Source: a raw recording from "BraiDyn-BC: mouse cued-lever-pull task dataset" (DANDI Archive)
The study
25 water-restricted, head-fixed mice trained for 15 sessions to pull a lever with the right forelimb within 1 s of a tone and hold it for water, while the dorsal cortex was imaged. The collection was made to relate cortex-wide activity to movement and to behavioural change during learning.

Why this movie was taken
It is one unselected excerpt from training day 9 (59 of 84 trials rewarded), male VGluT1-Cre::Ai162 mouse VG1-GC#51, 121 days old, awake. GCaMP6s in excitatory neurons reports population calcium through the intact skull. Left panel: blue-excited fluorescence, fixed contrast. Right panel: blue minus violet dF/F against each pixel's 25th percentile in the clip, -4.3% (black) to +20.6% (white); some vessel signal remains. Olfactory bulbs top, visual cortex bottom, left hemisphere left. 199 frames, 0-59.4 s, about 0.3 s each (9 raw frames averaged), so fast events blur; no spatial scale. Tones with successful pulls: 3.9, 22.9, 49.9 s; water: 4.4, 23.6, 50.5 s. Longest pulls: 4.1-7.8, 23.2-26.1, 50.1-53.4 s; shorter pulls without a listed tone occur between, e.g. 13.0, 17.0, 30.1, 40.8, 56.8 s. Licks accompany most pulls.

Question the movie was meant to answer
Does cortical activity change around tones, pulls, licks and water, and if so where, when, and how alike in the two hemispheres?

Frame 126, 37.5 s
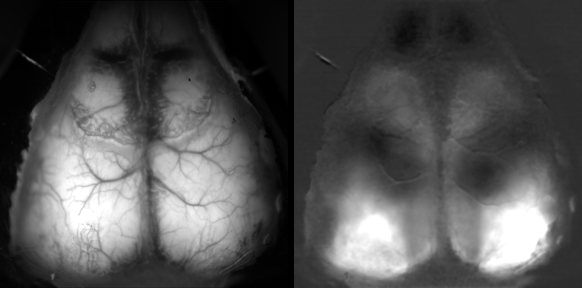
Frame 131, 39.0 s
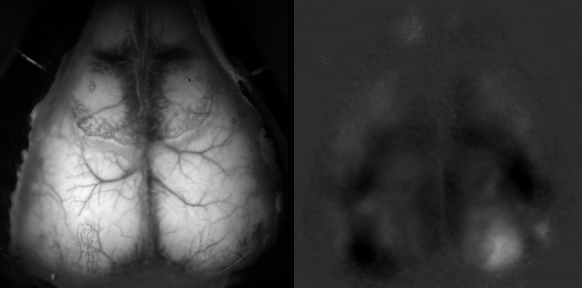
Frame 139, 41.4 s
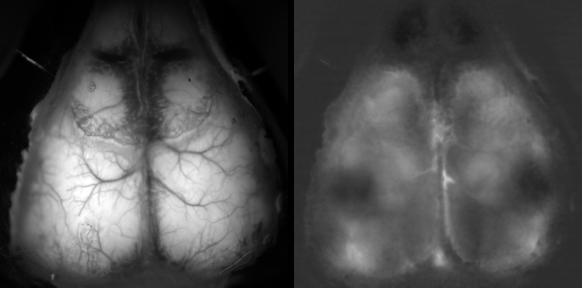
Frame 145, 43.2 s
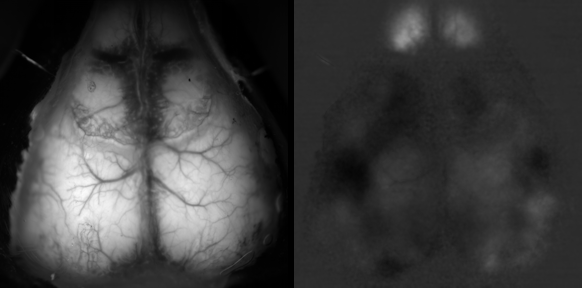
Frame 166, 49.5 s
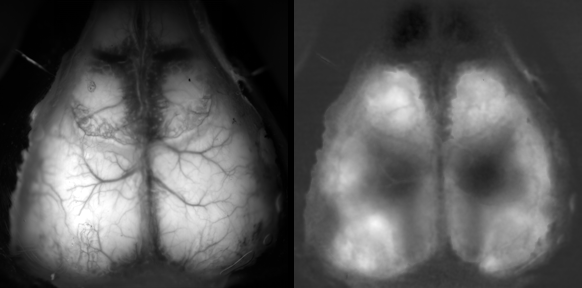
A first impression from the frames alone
Bilateral visual bursts arrive with low limb cortex and precede pulls. Visual cortex brightens steeply on both sides at 37.2-37.5 s and at 49.2 s, and per the notes at 39.9 s. Each time limb somatosensory cortex is low, and the bulbs are dark in the 37.2-37.5 and 49.2-49.5 s frames. Each burst is followed within about 1 s by a recorded pull (37.5, 40.8, 50.1 s) and the pull pattern replaces it. Candidates are a gaze shift, eye opening or blink, an arousal transition, or stray light. Similar bursts occur in this mouse at rest without pulls, so a link to pulling may be chance, and three cases cannot settle it.

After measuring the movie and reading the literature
Brief two-sided visual cortex flashes between lever pulls
A mouse's visual cortex lit up briefly on both sides three times without any recorded visual stimulus, each time at or up to 0.9 s before a lever pull, but 9 of 12 pulls had no such flash and one minute of recording cannot show that the flashes predict movement.

First, what could not be tested: eye, pupil and face video were not available, so no cause is shown; and three bursts in 60 of 1800 s cannot settle a link to pulling.

The flashes themselves are real. At 37.2-37.5, 39.9 and 49.2 s both posterolateral visual areas brighten by about 5 to 24% in the blue channel, within one or two 0.3-s frames. They are the three largest one-frame jumps on both sides. Image shift is at most 0.02 pixel, and the area outside the brain peaks later. Averaging blurs timing but does not create the rise, and blue light alone shows it.

The description around them needs trimming. Limb cortex is low, but that is its usual level between pulls (median -0.2%). The bulbs are indeed low. Burst one peaks in the frame in which the pull begins; the other two lead by 0.9 s. Limb cortex then rises.

Do bursts announce pulls? All three of the largest sit at or before one (P=0.015), and after allowing for 42 choices of threshold and window the result is borderline, P=0.05. That speaks against dismissing it. But with a lead of at least 0.3 s it is two of three (P=0.075); with nine bursts above 5% it is three against 2.8 expected. From the pulls' side, nine of twelve have no burst at or just before them, and mean visual signal before onset is not raised (2.25% against 2.93%), only after.

Elsewhere, bilateral visual rises occur in all five other movies, but the exact signature, with quiet limb cortex and low bulbs, occurs in only one of 48 bursts, in another mouse, with a pull 1.7 s later. The same mouse at rest before training makes maps alike at up to r=0.90 without pulling, mostly with limb cortex joining in.

I infer an eye or eyelid movement, or a spontaneous bilateral motif. Mouse V1 responds to saccades without retinal input; ongoing activity is largely bilateral. Epileptiform events fit poorly in place, and the authors report none. A preparatory sequence remains possible: at 49.5 s frontal cortex jumps before the tone, in one trial.

The source paper describes visual cortex and bulb matching pupil dilation around pulls, and I found no such burst in it. The nearest work found limb cortex most informative early and visual cortex only close to the pull. What is left as new is small: discrete visual bursts before at most 3 of 12 pulls.

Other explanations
All causes are inferred; none was tested.
1. Saccade, blink or eye opening (about 45%). For: abrupt, bilateral, visual areas lead, no listed stimulus; V1 responds to saccades even in retina-silenced mice (PMC9534749). Against: no eye data.
2. Spontaneous bilateral or arousal/facial-movement motif (about 30%). For: ongoing activity is largely bilateral without movement (PMC6510533). Against: monocular V1 is among the less bilateral areas there; pupil-linked maps favour medial sensorimotor cortex (PMC11209646), flat here.
3. Pre-pull preparation or tone anticipation (about 12%). For: 3 of 3, family-wise P=0.05; frontal cortex rises before the tones at 22.9 and 49.9 s; visual cortex reached 12% at 3.0 s, before the 3.9 s tone and 4.1 s pull. Against: pull-triggered mean flat; visual rise before two of three tones only, and the 3.0 s rise has high limb cortex.
4. Light change or imaging artefact (about 5%). Against: shift and corner tests. Room light reaching the eyes is not excluded; light shield and carbon cement block excitation light.
5. Epileptiform event (about 3%). For: large, brief, bilateral; left ROI halves in 0.3 s. Against: such events favour anterolateral cortex, 0/7 in Slc17a7-Cre;Ai95 and 1/5 in Slc17a7/Ai93; this Ai162 cross was not found in the passages read; the authors report none.
Remaining about 5%: other.

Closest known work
Nearest, PMC9671502 (opened): widefield before self-initiated lever pulls; limb cortex most informative early, visual cortex decodes closest to the pull, and the signal has a negative pre-pull phase. Left as new here: discrete focal bilateral visual bursts in 3 of 12 pre-pull windows, not shown to predict.
PMC9534749 (opened): mouse V1 responses to saccades, about 3/min head-fixed, partly non-visual. Same: V1 activation without external stimulus. Differs: electrophysiology, no pulls.
PMC10506534 (opened): saccade responses across mouse visual areas on grey screen. Differs: cellular imaging, small fraction of cells.
PMC6510533 (opened): bilateral ongoing widefield activity without movement. Differs: not sorted into bursts before pulls.
PMC11209646 (opened): pupil-linked voltage and haemodynamic maps. PMC5604087 (opened): epileptiform events, different location.

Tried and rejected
Motion and stray imaging light as the cause. 'Limb cortex specially low'. A general burst-to-pull link at thresholds of 4-8%. My earlier statement that the full signature is absent from all other movies: corrected to 1 of 48 bursts. Pull-triggered rise before onset: none, while the same measure detects the rise after onset.
Could processing create it? Averaging 9 raw frames blurs timing by up to 0.3 s, which makes burst 1's lead uncertain; it cannot create a rise. A fixed per-pixel 25th-percentile baseline and violet subtraction did not, since blue alone shows it. Clipping understates peaks. Excerpting matters most: 60 of 1800 s.
Limits: hand-placed ROIs, burst cut-off scaled to each movie, one clip each.

